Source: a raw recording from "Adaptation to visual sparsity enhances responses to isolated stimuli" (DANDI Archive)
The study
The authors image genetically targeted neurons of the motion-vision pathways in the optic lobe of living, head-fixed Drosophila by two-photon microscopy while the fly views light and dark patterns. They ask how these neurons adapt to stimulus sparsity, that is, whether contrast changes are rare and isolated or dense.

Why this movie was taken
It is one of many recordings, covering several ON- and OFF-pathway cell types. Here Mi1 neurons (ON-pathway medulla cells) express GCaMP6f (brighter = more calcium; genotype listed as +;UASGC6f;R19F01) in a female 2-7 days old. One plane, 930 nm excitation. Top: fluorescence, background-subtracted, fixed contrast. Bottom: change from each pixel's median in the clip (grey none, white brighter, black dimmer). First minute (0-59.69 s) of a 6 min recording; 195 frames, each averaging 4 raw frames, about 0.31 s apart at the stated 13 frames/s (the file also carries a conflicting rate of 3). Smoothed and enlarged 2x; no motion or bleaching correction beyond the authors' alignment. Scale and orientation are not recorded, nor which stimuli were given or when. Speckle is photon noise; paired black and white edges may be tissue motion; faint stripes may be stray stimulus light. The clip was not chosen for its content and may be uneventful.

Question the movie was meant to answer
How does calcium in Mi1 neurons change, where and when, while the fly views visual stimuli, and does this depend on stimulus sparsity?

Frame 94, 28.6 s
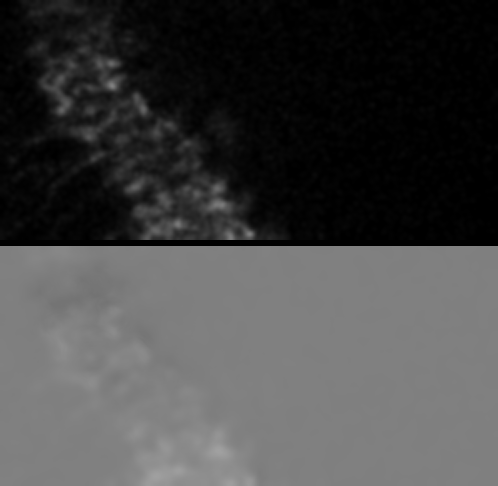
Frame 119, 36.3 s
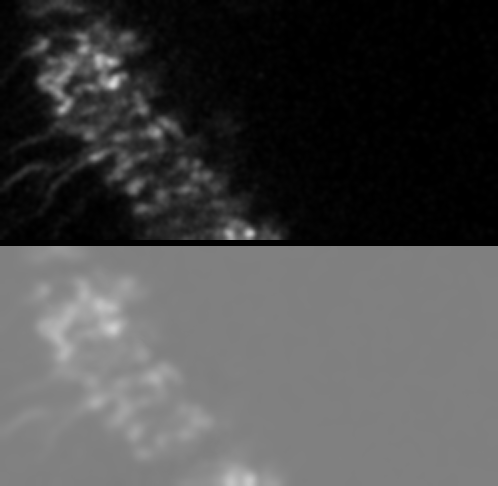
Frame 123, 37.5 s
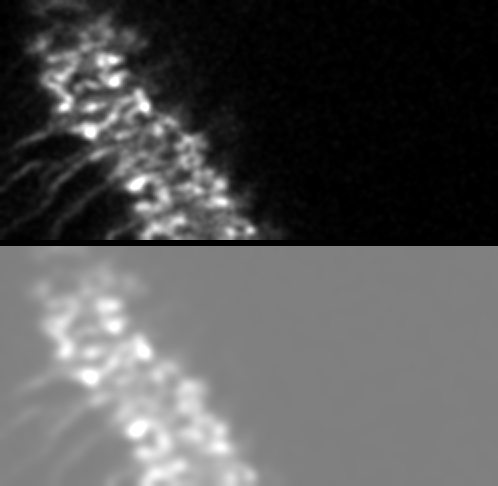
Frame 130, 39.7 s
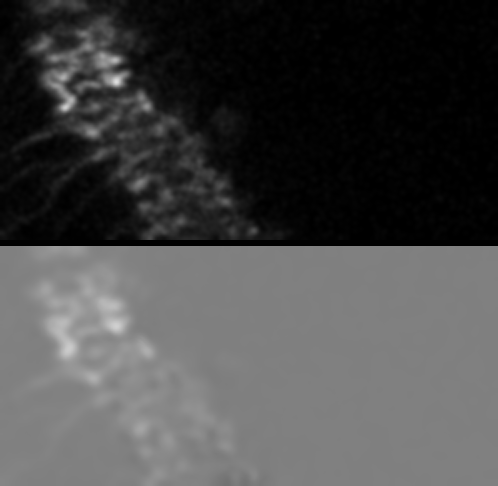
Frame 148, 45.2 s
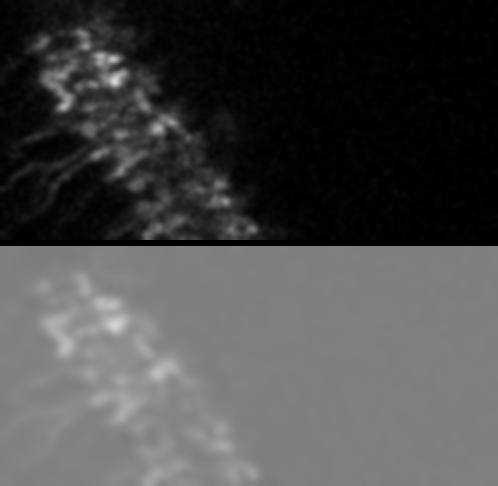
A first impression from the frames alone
Columns about to be shut off last dip or lag, then rebound as the shutdown starts at the opposite end. Seen: before the downward sweep near 28 s the lowest arbors eased and then reached their strongest level. Before the upward sweep near 39 s the upper columns dipped and rebounded while the lower ones were already falling. Near 46 s the topmost arbors gained calcium as the lower ones lost it. The rebounding end switches with sweep direction, so it is not a fixed gain difference. Established: Mi1 receptive fields have been reported to have an antagonistic surround. Inference: a dark edge entering the surround may release a column from lateral inhibition and boost it just before its own centre darkens. A patterned stimulus with a dark bar followed by a bright one would look the same.

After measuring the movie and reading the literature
Light-sensing columns flare just before they shut off
In one fly, light-preferring nerve cells flare in sequence, column by column, just before a sweeping visual event shuts them off, and many dip first, but the recording cannot say whether the circuit or the unrecorded stimulus makes the flare.

The tests that would name the cause could not be run: there is no stimulus record, no single dark edge, no surround map and no silencing. What follows separates what is seen in one fly from what is guessed.

Mi1 neurons signal brightening. Here their columns go quiet in orderly sweeps, and the first reader noticed that the last columns to fall dip and then flare. Both are real: lower columns go 9.7, 4.0, 13.1 dF/F before the 28 s shutdown, upper ones 7.4, 2.7, 7.7 around 39 s, against quiet noise of at most 0.22. Shifts, saturation and background are too small to explain this, and averaging four raw frames blurs timing but does not create a dip. Focus cannot be checked.

The description needs narrowing. The flare travels with the shutdown in 4 of 4 sweeps and reverses with direction. A clear dip and rebound is found in 18 of 37 regions at 28 s, 21 at 39 s and all 37 at 56 s, a sweep the first reader did not cite. There even the first-swept columns take part, and the dip begins almost everywhere before the sweep. The 46 s event has no dip.

Another fly helps. Tm1 neurons, which signal darkening, burst in the same four sweeps in the same directions. The sweeps are therefore programmed stimuli that very probably contain a darkening (inference). The Mi1 flare and Tm1 burst lie within 0.16 s on average per sweep, whatever decay correction is used, but the flashes allow a clock offset near 0.5 s, so their order is not settled.

Three explanations remain. A bright feature may run just ahead of the dark one (about 40%). Against it, the rise travels faster than the fall at 56 s, where a rigid bar predicts equal speeds. A dark edge may release Mi1 from surround inhibition, as the first reader proposed (about 33%). Tm1's near-silence in the dips favours it over a dark bar followed by a bright one, but the 56 s dip precedes the sweep, and Mi1 clearly leads Tm1 in only 18 of 56 bin-sweeps. Mi1 may also respond positively to isolated dark edges (about 12%), as the dataset abstract describes for sparse stimuli.

The source paper could not be found; its abstract does not mention this. Mi1's ON and slow OFF subfields, and its suppression by the wide-field neuron C2, are in print. Only the travelling flare, in one fly, is left as new, and the rebound could not be tested in any other movie. The event is confirmed in corrected form; its mechanism is undecided.

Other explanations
1. Release from an antagonistic surround by an approaching dark edge (about 33%). For: the pulse follows sweep direction in 4 of 4; the rise travels faster than the fall at 56 s; Tm1 stays at or below 0.3 dF/F in the matching bins during the 28 and 39 s dips, and below 0.5 in 12 of 14 bins during the 56 s dip (1.12 and 0.90 in the other two), although Tm1 gives about 2 at 22 s. So a sharp local darkening probably does not cause the dips, which speaks against a dark bar followed by a bright one. Against: the 56 s dip starts before the sweep; first-swept columns rebound too; only 18 of 56 bin-sweeps lead Tm1 clearly; a gradual darkening could escape Tm1; Tm1 is another fly. Surround mapping and silencing: not possible here.
2. Mi1 responding positively to an isolated dark edge (about 12%). For: pulses close in time to Tm1, and the dataset abstract reports positive responses to light and dark sparse stimuli. Against: Mi1 ends at its floor after each sweep; at the 22 s Tm1 event Mi1 averages only 0.2 (but some upper bins rise to about 3 by 22.8 s, which may be a later stimulus); a clock offset would make Mi1 lead.
3. Adaptation or state change (about 10%). Could make the near-simultaneous 56 s dip; does not order the pulse by position.
4. Motion, focus, saturation, splicing, noise or processing (under 5%): see the artefact checks; the matching sweeps in another fly argue against it for the travel, not for the dip itself.

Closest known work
Nearest opened: PMC13211874 (passages read). GCaMP6f in Mi1; flashes give a transient, a plateau and a return to baseline; Mi1 fields have a fast ON and a slow OFF subfield (citing Arenz 2017); C2 silencing enhances Mi1 ON peaks, and wide-field, ON-responsive C2 is proposed to help build centre-surround organisation. Same: cell, indicator, an inhibitory source that a dark edge might withdraw. Left as new: only the travelling flare before shutdown, in one fly with an unknown stimulus.
PMC8371135 (passages read): CT1 is excited by OFF bars at its centre and by ON bars around it; Tm9 has a centre and surround. Same: opposite-contrast surround drive. Different: OFF-pathway cells, bar mapping.
PMC6823504 (passages read): Mi1 voltage and glutamate filters at slow frame rates. Different: stochastic stimuli, no sweeping edge in the passages read.
PMC11450186 and PMC8967382 (search openings only): luminance gain control; not opened.

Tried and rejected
- Motion: small shifts on 22 frames. Saturation and stray light: negligible. Focus: not testable.
- Restriction to one side of the band: both halves show the 56 s dip and rebound.
- Decay correction as the cause of the Mi1-Tm1 match: centroid differences per sweep stay within -0.16 to +0.03 s for decay factors 0.45-0.72.
- Exact Mi1-to-Tm1 latency: not obtainable. Flash estimates were 0.54 s and -0.24 to -0.84 s for rise minus fall; Tm1 flash responses are double-peaked, and one assumed flash period (2.00 s) gave the wrapped value -1.49 s.
- Per-bin half-rise times at 28 and 39 s catch the earlier plateau in several bins (values near 24.8 or 37 s) and were not used; the rise-speed test was therefore possible only at 56 s.
- Tm1 as a darkening test for the 39 s dip: the lower end is already swept then (maximum 3.75), so only bins 1-4 were used.
- An earlier statement that the 22 s event gives no Mi1 response was too strong: upper bins rise to about 3 by 22.8 s.
- Rebound in other Mi1 or Tm3 clips: no matched stimulus, not counted.

